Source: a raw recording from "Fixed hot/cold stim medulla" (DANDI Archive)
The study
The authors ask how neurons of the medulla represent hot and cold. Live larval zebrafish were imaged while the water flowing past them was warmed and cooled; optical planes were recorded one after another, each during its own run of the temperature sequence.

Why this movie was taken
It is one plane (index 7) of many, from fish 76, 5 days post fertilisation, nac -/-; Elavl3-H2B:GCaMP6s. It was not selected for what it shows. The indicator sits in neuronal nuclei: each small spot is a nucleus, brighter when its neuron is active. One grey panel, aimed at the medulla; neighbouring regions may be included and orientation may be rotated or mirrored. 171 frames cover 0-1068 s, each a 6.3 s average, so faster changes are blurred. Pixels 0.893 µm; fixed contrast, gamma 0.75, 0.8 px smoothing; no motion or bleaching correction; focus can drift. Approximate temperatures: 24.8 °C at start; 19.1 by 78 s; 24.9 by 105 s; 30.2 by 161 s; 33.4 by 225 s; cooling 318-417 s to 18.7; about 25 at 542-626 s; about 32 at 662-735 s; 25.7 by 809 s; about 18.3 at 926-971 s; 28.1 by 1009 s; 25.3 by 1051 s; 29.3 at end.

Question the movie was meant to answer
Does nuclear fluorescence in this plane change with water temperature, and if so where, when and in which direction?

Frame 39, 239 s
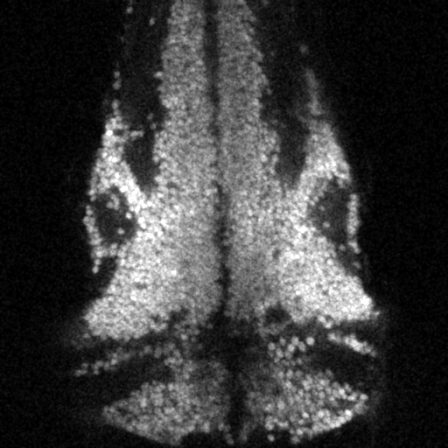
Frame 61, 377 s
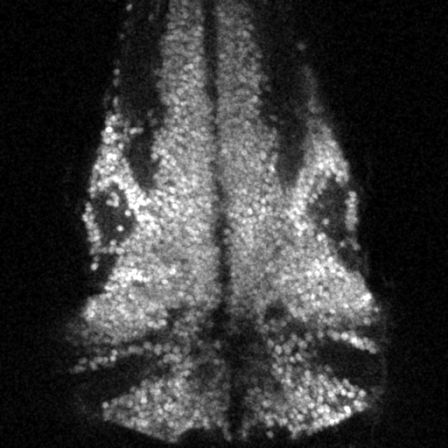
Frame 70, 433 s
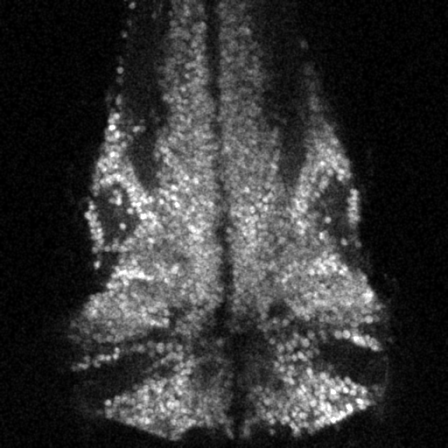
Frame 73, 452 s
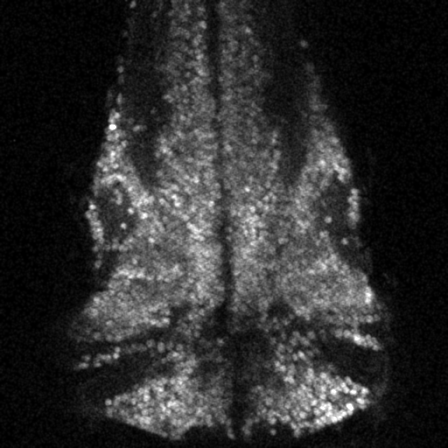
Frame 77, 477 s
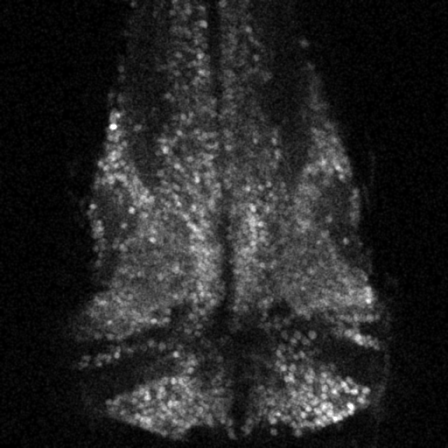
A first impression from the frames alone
Two plane-wide calcium surges ignite in hot water and outlast the heat by minutes. Seen: nearly every nucleus brightens within one or two frames at 232-239 s and again at 710-722 s, holds a plateau for more than a minute, and recovers in water of other temperatures. Both surges start near 32-33 °C, and none starts when the last warming reaches only 28-29 °C. Notes from other planes report that this fish surged in both hot periods and that three other fish did not. Inference: an individual, heat-lowered threshold for self-sustaining excitation, closer to spreading depolarization or a prolonged seizure than to temperature coding. The background does not mention it, and it would contaminate any warm or cold tuning computed from this fish.

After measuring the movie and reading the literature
Hot water twice ignites one fish's hindbrain
In one larval zebrafish, water at about 32-33 °C set off a sudden brightening of nearly every measured neuron in 4 of 4 hot periods over two imaging planes, lasting more than a minute into cooling, while three other fish given the same kind of heating showed it in 0 of 8.

Limits first: no voltage, movement, heart or oxygen record exists here, so cause and mechanism are untested, and everything comes from one fish.

Within those limits the surge is real. In fish 76 plane 7 the tectum brightens at 232 s in 33 °C water and the hindbrain follows at 239 s; it happens again at 710-722 s in steady 31.9 °C water. Of 404 nuclei chosen without reference to the surges, 97.3% and 97.5% rose more than 1.5-fold and 93-94% more than doubled. Background stayed low and in-plane drift was gradual. Averaging 15 raw frames could blur the onset but could not make a plateau longer than a minute.

The other opened plane of this fish repeats it, so 4 of 4 hot periods ignited. Four movies of three other fish gave 0 of 8; at most 33% of surge-blind nuclei, or 41% with a selection favouring responders, rose in heat. Fish 88 and 90 were at least as hot; fish 73 was cooler. Heat is needed in these records but sets no fixed threshold: at about 31.9 °C one run waited about 50 s, the other 5-10 s.

Onset order varies. Plane 7 went tectum first twice. In plane 9's second event a front moved from the spinal end forward at about 30 µm/s, robust to threshold and side, after medial nuclei dimmed to 0.74x. That would suit a spreading depolarization. But both features are confined to this 1 of 4 events: in the other three no slow front is resolved, and medial activity rose to 1.3-1.5x beforehand. The same event also partly fell and re-ignited within about 30 s. A prolonged heat-evoked seizure is the better guess; 6.3 s calcium averages cannot settle it.

The first reader's 'outlasts the heat by minutes' needs trimming. Surge 1's tail overlaps cooling that also excites other fish. Surge 2 stays above 80% for about 90 s after cooling starts.

The record does not mention surges, and the source paper was not found. The nearest opened paper reports that hyperthermia evokes ictal-like discharges in larval zebrafish. PTZ seizures are known to recruit the whole larval brain. Andreassen 2022, which I recall as showing a heat-induced global depolarization, could not be opened. The kind is known; what may be new is reversible, repeated near-total recruitment at 32-33 °C with cellular detail. For users of these data, tuning computed from these two planes would be dominated by the surges (inference). Field or voltage recording with oxygen and heart rate during graded heating, and the raw 2.4 Hz frames of all planes, would decide.

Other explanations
1. Strong ordinary warm response merging with cold response (about 10%). For: other fish brighten on cooling; fish 90 p13 brightens partly in heat; medial nuclei ramp up before 3 of 4 ignitions. Against: abrupt near-total recruitment, up to about 50 s late in steady 31.9 °C water; 41.4% at most in other fish. It probably contributes to surge 1's tail.
2. Struggling or arousal driving the tissue (about 8%). For: heat is aversive. Against: near-total recruitment, long plateau. No movement record, so it cannot be excluded as trigger.
3. Optical or acquisition artefact (about 2%): gain step, z-jump, temperature-dependent GCaMP brightness. Against: low, nearly steady background, gradual drift, region-by-region onset, different latencies, not seen in other fish, 6-7x size. A midline or dark-area control is weak, since bright tissue scatters into it (dark area 1.08x), and z-motion was not measured directly.
4. Unassigned (about 5%).
Not exclusive, untested: low oxygen in warm water, laser heating, poor circulation, illness or mounting damage as the cause of this fish's susceptibility. Both fish 76 runs start bright and fade, compatible with an altered state before each run. Full return to baseline argues against a terminal state.

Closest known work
Nearest opened: PMC7035958 (review, passages read). It states that hyperthermia evokes brief and long ictal-like discharges in immobilised zebrafish larvae, citing Hunt 2012 (not opened). Same: heat alone can provoke seizure-like activity. Differs: electrophysiology in forebrain or midbrain. Left as possibly new: repeated reversible recruitment of nearly all imaged hindbrain and tectal nuclei at 32-33 °C, seen cell by cell, in one fish.
PMC6424556 (opened): PTZ seizures recruit all major regions in a rapid anterior-to-posterior order. Same: whole-brain recruitment; plane 7's order. Differs: drug-induced; plane 9's second event runs the other way, slowly.
PMC12308358 (opened; trout EEG): summarises Andreassen 2022 as finding that calcium activity in larval medulla and tectum declines before the thermal limit and depends on oxygen. Same: heat disturbs larval brain activity. Differs: decline rather than surge in the passages read.
PMC9522358 (Andreassen 2022): not in the open collection. From memory only, a lead: GCaMP6s imaging of a global brain depolarization at or beyond the upper thermal limit. If so it is the nearest precedent, at higher temperature.
PMC12540463 (opened; rodent slices): no useful speed or heat passage; the speed comparison rests on general knowledge.

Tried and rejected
Gain step, clipping, splice: no support. Sudden in-plane shift: none. Unregistered first traces: discarded, drift mixed nuclei. Selection on the surge image: replaced by surge-blind selection; fractions fall slightly, conclusion unchanged. Uniform simultaneous onset: rejected. Single temperature threshold: rejected. Fixed duration: rejected (above 80% for 188, 101 and 207 s; plane 9's second span merges with a cold hump). Slow front as a general feature: rejected, 1 of 4. Quieting before ignition as a general feature: rejected, 1 of 4, opposite in 3. Midline as a dye-free control: unusable because of scatter. The first reader's notes on other planes were re-measured only in the five movies opened. Averaging: the 15-frame average cannot create a long plateau but blurs onset order and speed; one optical plane cannot show whether the brain outside it joined, nor the origin; raw 2.4 Hz frames were not available.

